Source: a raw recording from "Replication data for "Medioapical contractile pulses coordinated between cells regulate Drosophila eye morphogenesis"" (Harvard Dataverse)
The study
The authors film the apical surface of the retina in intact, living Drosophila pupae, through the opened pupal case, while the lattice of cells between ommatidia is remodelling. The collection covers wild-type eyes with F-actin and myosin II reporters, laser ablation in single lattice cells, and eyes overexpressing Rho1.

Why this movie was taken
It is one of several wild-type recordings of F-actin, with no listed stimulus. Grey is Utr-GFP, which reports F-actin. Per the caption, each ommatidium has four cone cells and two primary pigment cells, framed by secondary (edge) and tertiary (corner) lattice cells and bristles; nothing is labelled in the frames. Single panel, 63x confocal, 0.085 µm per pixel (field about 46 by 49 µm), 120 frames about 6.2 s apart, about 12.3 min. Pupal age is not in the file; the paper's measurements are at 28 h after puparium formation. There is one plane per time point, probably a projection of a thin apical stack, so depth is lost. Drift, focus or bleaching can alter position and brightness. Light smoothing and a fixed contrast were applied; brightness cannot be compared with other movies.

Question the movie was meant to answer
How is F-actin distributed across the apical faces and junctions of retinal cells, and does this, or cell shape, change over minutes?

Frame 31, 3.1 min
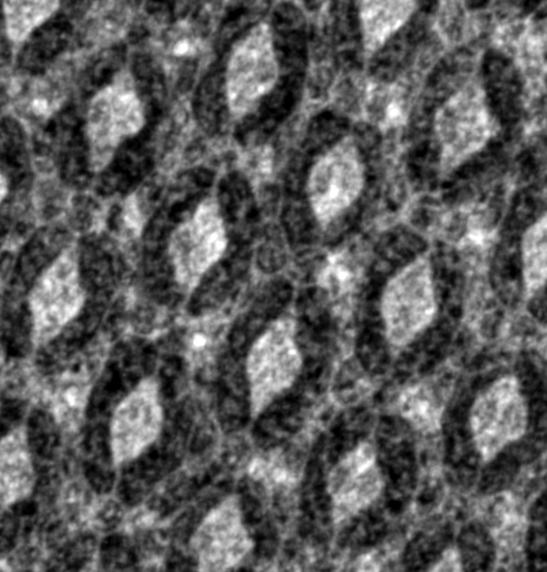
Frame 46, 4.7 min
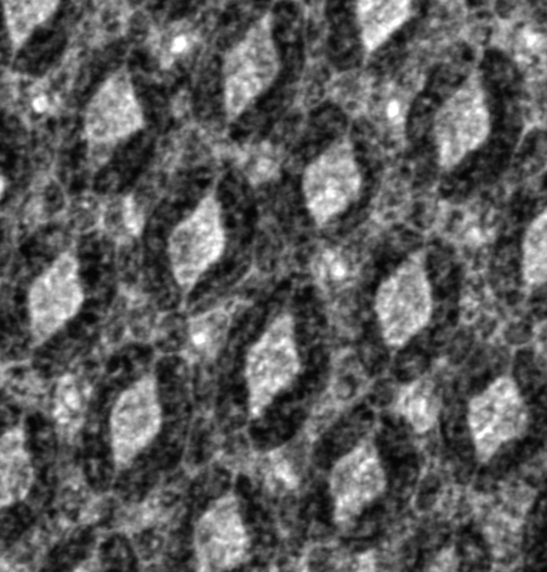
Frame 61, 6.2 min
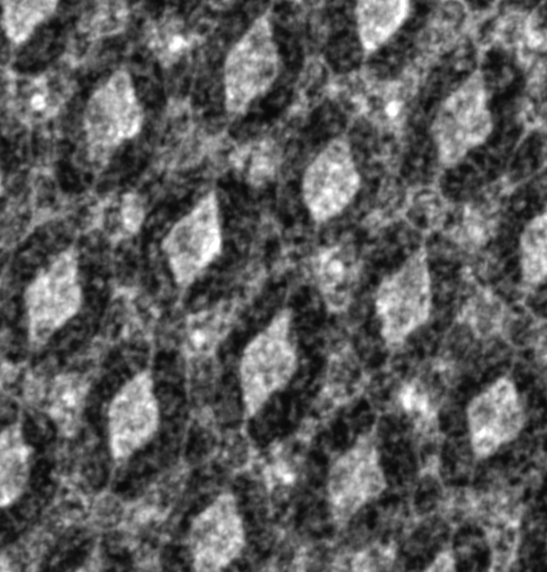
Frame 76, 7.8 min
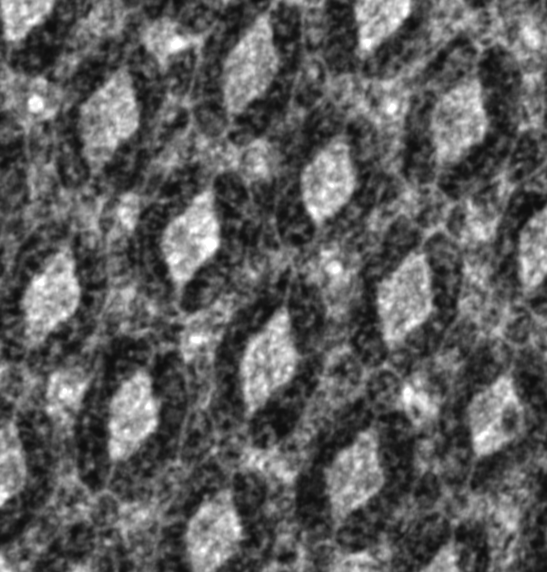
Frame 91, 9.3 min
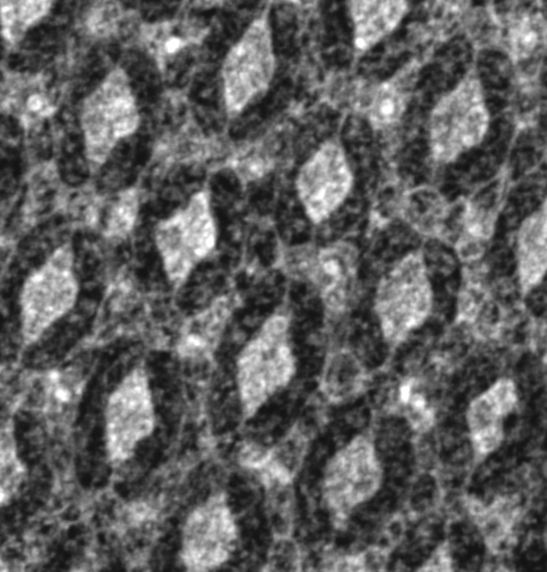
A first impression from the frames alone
One side of a cone quartet thins its F-actin web minutes before that flank turns concave. Seen in frames: this quartet is fairly evenly filled at 0-1 min, but from about 2.1 min a rounded dimmer area occupies one side while the opposite edge stays bright, and this asymmetry is visible in many frames to about 6.3 min. Near 9.1-9.8 min the same side becomes concave, then straightens by about 10.9. Together with the rightmost quartet, where a gap also came before a notch, this suggests (inference) that local web loss makes a cone margin easier to deform. The dim area is large enough to be a single cone cell, so the four cells may regulate their webs separately. Two cases do not establish cause.

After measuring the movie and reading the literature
Dim cone-cell patch does not predict a dent
In one lens-cell cluster of a fly eye, an actin-poor patch already present at the start deepens slightly and refills before the cluster's outline bends in on two opposite sides, and across 27 clusters dim patches do not predict dents minutes later.

First, what failed or could not be run. The lagged link between dim web and bent flank came out against the claim. A junction marker, depth series and perturbation are absent, so cell identity, height change and cause are untested.

The four lens-secreting cone cells of each ommatidium carry a bright apical F-actin web. The first reader proposed that one side of the central-left quartet thins its web and that this flank then gives way.

The dim patch is real. At the left vertex, signal relative to the right vertex fell from 0.71 to 0.59 by about 5.5 min, then recovered. But the quartet was already the most left-dim of 11 at the start. It is not a field-wide change, since the right half brightened, although sharpness correlates 0.40 after detrending.

The shape change is also real, but not confined to the dim side. Around 9-10 min the upper-left flank bends in, and so does the lower-right flank diagonally opposite, by similar amounts at the two lower thresholds; at the highest, the upper-left bend is larger. The lower-right flank had bent before, at about 2 min. The dim side had partly refilled before the later bend.

If thinning softened a margin, dim flanks should become concave minutes later. Only 6 of 27 wild-type quartets and 48 of 108 flanks show even the predicted sign at 3-6 min. The pooled value is 0.00 to +0.08, while an injected coupling of 0.2 SD or more would fall outside the null; 0.1 SD would be missed. Sixteen of 29 late concavity peaks followed dimness, as chance gives. A weak negative value near zero lag remains; outlines drawn from brightness would produce some of it. In the index quartet alone a correlation at about 4 min exists, but it is stronger for the opposite flanks, as two slow signals in 12 min can give.

In the rightmost quartet the 'notch' is mainly a dark hole inside a surviving faint rim, so brightness and margin are one event there.

The hole itself is the remainder. Well inside the margin, deep dimming occurs in 3 of 27 quartets and clearly refills in 1; a looser margin gives 8 and 6 but admits concave outlines. Frame averaging cannot create a change lasting minutes, but a single projected plane could show a height change as a hole, and tissue beside two holes was also 8-20% dimmer.

Pulsatile medial myosin in cone cells is published (PMC8180261); F-actin holes would extend it. The source paper could not be opened.

Verdict: dim patch confirmed; even start and side-specific bend not; predictive interpretation not supported.

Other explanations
1. Local web loss softens the margin minutes later (first reader): about 6%. For: in #4 alone left intensity and left-flank deficit correlate at -0.53 to -0.59 at +3.6 to +4.1 min, and TL is next to the dim vertex. Against: the same left intensity correlates at -0.95 with the opposite flanks at +4.6 min, and the pooled test is null. In 9 dimming episodes the later same-flank deficit was +6.4 +/- 3.7 px and opposite-flank +10.9 +/- 8.6 px; low power.
2. Notches are thresholded holes, not deformations: favoured for #11 (rim persists); partial for #4 at the left vertex at high threshold, but its diagonal bends survive three thresholds.
3. Focus, height or projection: not the main cause of the #4 dimming, because its right half brightened and other quartets' ratios moved both ways (r -0.78 to +0.70 with #4), but sharpness correlates 0.40 after detrending. For the deep holes it remains open: neighbouring primary-cell signal beside the hole was also 8% low in Eye 3 #0 and 9-20% low in #11.
4. Primary pigment cells push or pull on the outline: plausible for the diagonal bends from published contractility; not tested.
5. Vesicle, bulge or apical surface leaving the imaged plane makes the holes: not excluded.

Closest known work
PMC8180261 (opened), the nearest: live imaging shows pulsatile apical-medial Myosin II meshworks in cone cells, with no directed flow. Same: the cone-cell medial web fluctuates. Differs: myosin, not F-actin; studied for junction exchange. What is left as new is only the deep F-actin hole in a few quartets; no such hole or outline lag appears in the passages read.
PMC12848579 (opened): actin fibres and area oscillation in primary pigment cells; cone cells excluded from analysis because the driver was inconsistent. Cites primary-cell medial-apical pulsing as needed for cone-cell shape.
PMC5443664 (opened): cone-cell shapes depend on N-cadherin-controlled contractility; myosin at contacts with a weaker apical mesh; no minute-scale holes in the passages read.
PMC7353141, PMC8908789 and the source PMC10737437: tried, not open.

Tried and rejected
Lagged cross-correlation in four flanks with circular-shift null, opposite-flank control and injected control, repeated at smaller injections and counted per quartet and flank; event tests from concavity peaks and dimming minima; three outline thresholds; sharpness and inter-quartet correlation for focus; ring-signal test for height change, inconclusive; Rho1 movie: negative only near zero lag, with four of six outlines having 2-12% bad frames. My first scan of deep minima caught concave notches near the hull edge, so it was replaced by the margin-excluded count. That count also lowered my first statement that two holes refill well: only Eye 3 #0 does so at both margins.

